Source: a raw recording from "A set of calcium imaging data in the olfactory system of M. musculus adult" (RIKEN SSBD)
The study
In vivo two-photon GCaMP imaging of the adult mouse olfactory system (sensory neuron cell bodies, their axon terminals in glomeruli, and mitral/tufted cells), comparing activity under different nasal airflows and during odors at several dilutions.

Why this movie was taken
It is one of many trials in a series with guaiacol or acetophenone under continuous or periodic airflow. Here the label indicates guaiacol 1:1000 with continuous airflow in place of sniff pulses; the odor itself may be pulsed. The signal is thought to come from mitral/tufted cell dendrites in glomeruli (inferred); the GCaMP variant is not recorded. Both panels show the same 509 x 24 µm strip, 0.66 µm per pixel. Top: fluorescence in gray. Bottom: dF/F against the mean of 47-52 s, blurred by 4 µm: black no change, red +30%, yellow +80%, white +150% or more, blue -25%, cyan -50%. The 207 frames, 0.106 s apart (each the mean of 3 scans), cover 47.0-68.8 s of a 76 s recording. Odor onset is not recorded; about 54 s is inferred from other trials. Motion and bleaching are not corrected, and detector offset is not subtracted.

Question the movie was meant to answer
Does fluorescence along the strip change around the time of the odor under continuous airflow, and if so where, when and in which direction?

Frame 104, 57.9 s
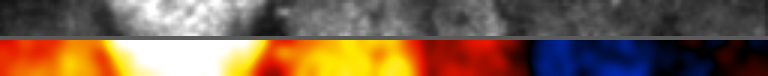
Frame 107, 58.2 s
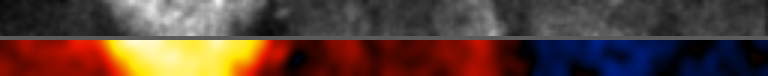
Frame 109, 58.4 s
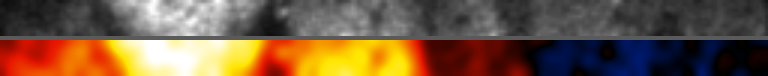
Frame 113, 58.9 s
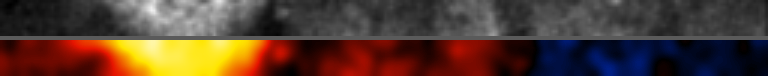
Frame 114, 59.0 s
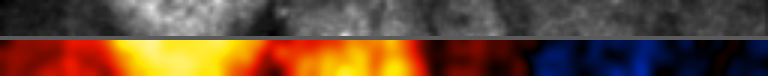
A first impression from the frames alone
A spot in the interglomerular gap builds up during the pulse train and decays over seconds instead of following the volleys. The spot is hardly distinct in the first volley (54.7-55.0 s). It is clear in raw fluorescence from about 56.9 s and stays elevated (roughly 20% on the display scale) through peaks and troughs. After the last volley it is still elevated at 60.9, 61.1, 61.3, 61.9 and 62.6 s, while the neighbour clears in a few tenths of a second and then goes below baseline. Slow clearance by the indicator is therefore not a sufficient explanation in the neuropil. The spot could be a juxtaglomerular cell body (an external or superficial tufted cell) with slow somatic calcium that integrates several pulses. It could also be a labelled glial or interneuron element. A cell that counts pulses and outlasts the odor at the border between two glomeruli would be a candidate source of the slow post-odor suppression.

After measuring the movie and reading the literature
Tiny spot beside a glomerulus outlasts odor pulses
In one imaged strip of mouse olfactory bulb, a spot about 6 by 8 µm at the edge of a glomerulus responded less to the first guaiacol pulse than to the second in 4 of 4 trials and stayed lit for about a second after the last pulse, clearly in one trial and weakly in three; what it is and why it does so is untested.

Limits first. This is one spot in one field. No z-stack, cell marker, indicator calibration or paired-pulse trial exists, so its identity and mechanism are untested.

At the edge of the dark gap between two glomeruli lies an object about 6 by 8 µm, faintly visible at rest. The first reader was right that it is distinct and outlasts the train in this movie. After the last volley the early glomerulus beside it is near baseline within a frame or two and the late neighbour within about half a second, but the spot remains raised (+20 counts on a rest of 32 at 61.1-61.5 s) and fades with a time constant of about 1.5-2 s. In-plane shift is at most 0.15 pixel and 0 of 339 control positions has such a tail. The tail repeats in 3 of 3 other guaiacol trials, but weakly (top 2-5% of controls).

Two corrections. The spot does follow the volleys, in 3 of 4 guaiacol trials by its local signal. And steady build-up through the train is seen only in this movie; in the others it peaks by volleys 2-4 and declines. What repeats in 4 of 4 is a first response smaller than the second: 2.5 then 26, -0.3 then 27, 10 then 34, 12 then 34 counts. It is undetectable at volley 1 in two trials and present in two.

The best explanation is one labelled element tied to the early glomerulus, with calcium or indicator decay of one to two seconds. A taper towards that glomerulus, a shared rise and fall in acetophenone, and fits with a slowed copy of its signal support this. Against it, a mixture of the two glomeruli without slow kinetics does almost as well in three trials, and linear slow kinetics overpredict the first response in 4 of 4. A supralinear indicator repairs this partly in one trial only. Control bumps inside the glomerulus also show small first responses, so the weak first volley may not be special to the spot.

The idea that the spot drives the slow post-odor suppression is not supported: suppression is stronger where the tail is weaker, and outlasts it. Another punctum clears slowly too.

The likely source paper could not be opened. PMC8059884 already reports facilitating and slowly ending odor signals in glomeruli, and PMC6597857 differing kinetics among cells of one glomerulus. What is left is a single small example, worth a full-frame paired-pulse test with identified cells and little more.

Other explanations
1. Pure linear low-pass of the early glomerulus (slow indicator or clearance and nothing else): 0.3. Gives pedestal and tail, overpredicts volley 1 in 4 of 4.
2. Slow plus supralinear indicator: 0.3, overlapping with the best explanation. With power 2 it predicts volley 1 in movie 85 acceptably (6.5 v 2.5, SD 2.1) but then underpredicts the tail (14 v 22), and still overpredicts volley 1 in 86-88 (17, 27, 28 v -0.3, 10, 12). A different saturation or threshold form was not tried.
3. Input from the late glomerulus or both: 0.2. Late low-pass predicts volley 1 about right in 85 and 88 but fails the tail in 86-88; the early+late low-pass mixture gives zero late weight in 85 and 86, and helps only in 87.
4. Glia or labelled interneuron: 0.15. The 0.6 s modulation in 3 of 4 trials argues against a purely slow glial signal; an interneuron is not excluded.
5. Estimator or background effect for the small first volley: 0.25. Background degree 2 raises volley 1 to 9.5 (85) and 6.9 (86), still well below volley 2 (36, 32), but control bumps show similar ratios.
6. Motion, defocus or display artefact for the spot itself: 0.03. Axial motion cannot be measured in a single plane.
7. Source of the slow suppression of the neighbour: 0.05. Suppression is larger in periodic trials (-14 to -18 counts v -4 to -7) where the tail is weaker than in 85, and outlasts it (about -14 at 67-68.8 s).

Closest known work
PMC8059884 (opened, passages): nearest. Glutamate on mitral/tufted dendrites shows facilitating rises over successive inhalations and prolonged increases that return slowly to baseline after offset; external tufted entrainment is proposed. Same: facilitation over samples, slow offset. Different: neuropil of whole glomeruli. Left as new: only that one small border spot has a weaker first response and longer tail than the neuropil beside it. 
PMC6597857 (opened, passages): sister tufted and periglomerular somata of one glomerulus differ in time to peak and duration; 0.25 Hz inhalation, so no pulse train. 
PMC3578271 (opened, passages): ON, OFF and inhibited juxtaglomerular cells, about 80% within 20 µm of the glomerular border; no second-pulse recruitment in the passages read. 
PMC6397951 (opened, passages): glomerulus-specific onset latencies of juxtaglomerular cells; onset only. 
PMC6620393 (abstract only): slow-membrane vasopressin tufted cells at the medial glomerular border. 
PMC5890244 (abstract only): diverse sister mitral/tufted responses.

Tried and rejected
Rejected: in-plane motion; light bleed as source of the tail, by ring subtraction and bump over smooth background; spot as cause of the suppression. Not rejected: slow plus supralinear indicator, mixed input, estimator effect on volley 1. 
Could processing make it? Each frame averages 3 scans (0.106 s), which cannot create a 1-2 s tail or remove a whole volley; light smoothing enlarges the spot slightly; the 4 µm blur of the dF/F panel was not used. Gray values were re-linearised from gamma 0.8 and the darkest gap pixels reach 0, so the gap side of the ring may be clipped; the spot itself peaks at 130 of 255 in movie 85 and is not saturated. The late glomerulus nears saturation, so its peaks in the fits are unreliable. The movie ends at 68.8 s of 76 s and shows one plane. Acetophenone cannot test volley-2 recruitment, since that glomerulus responds once and then drops.

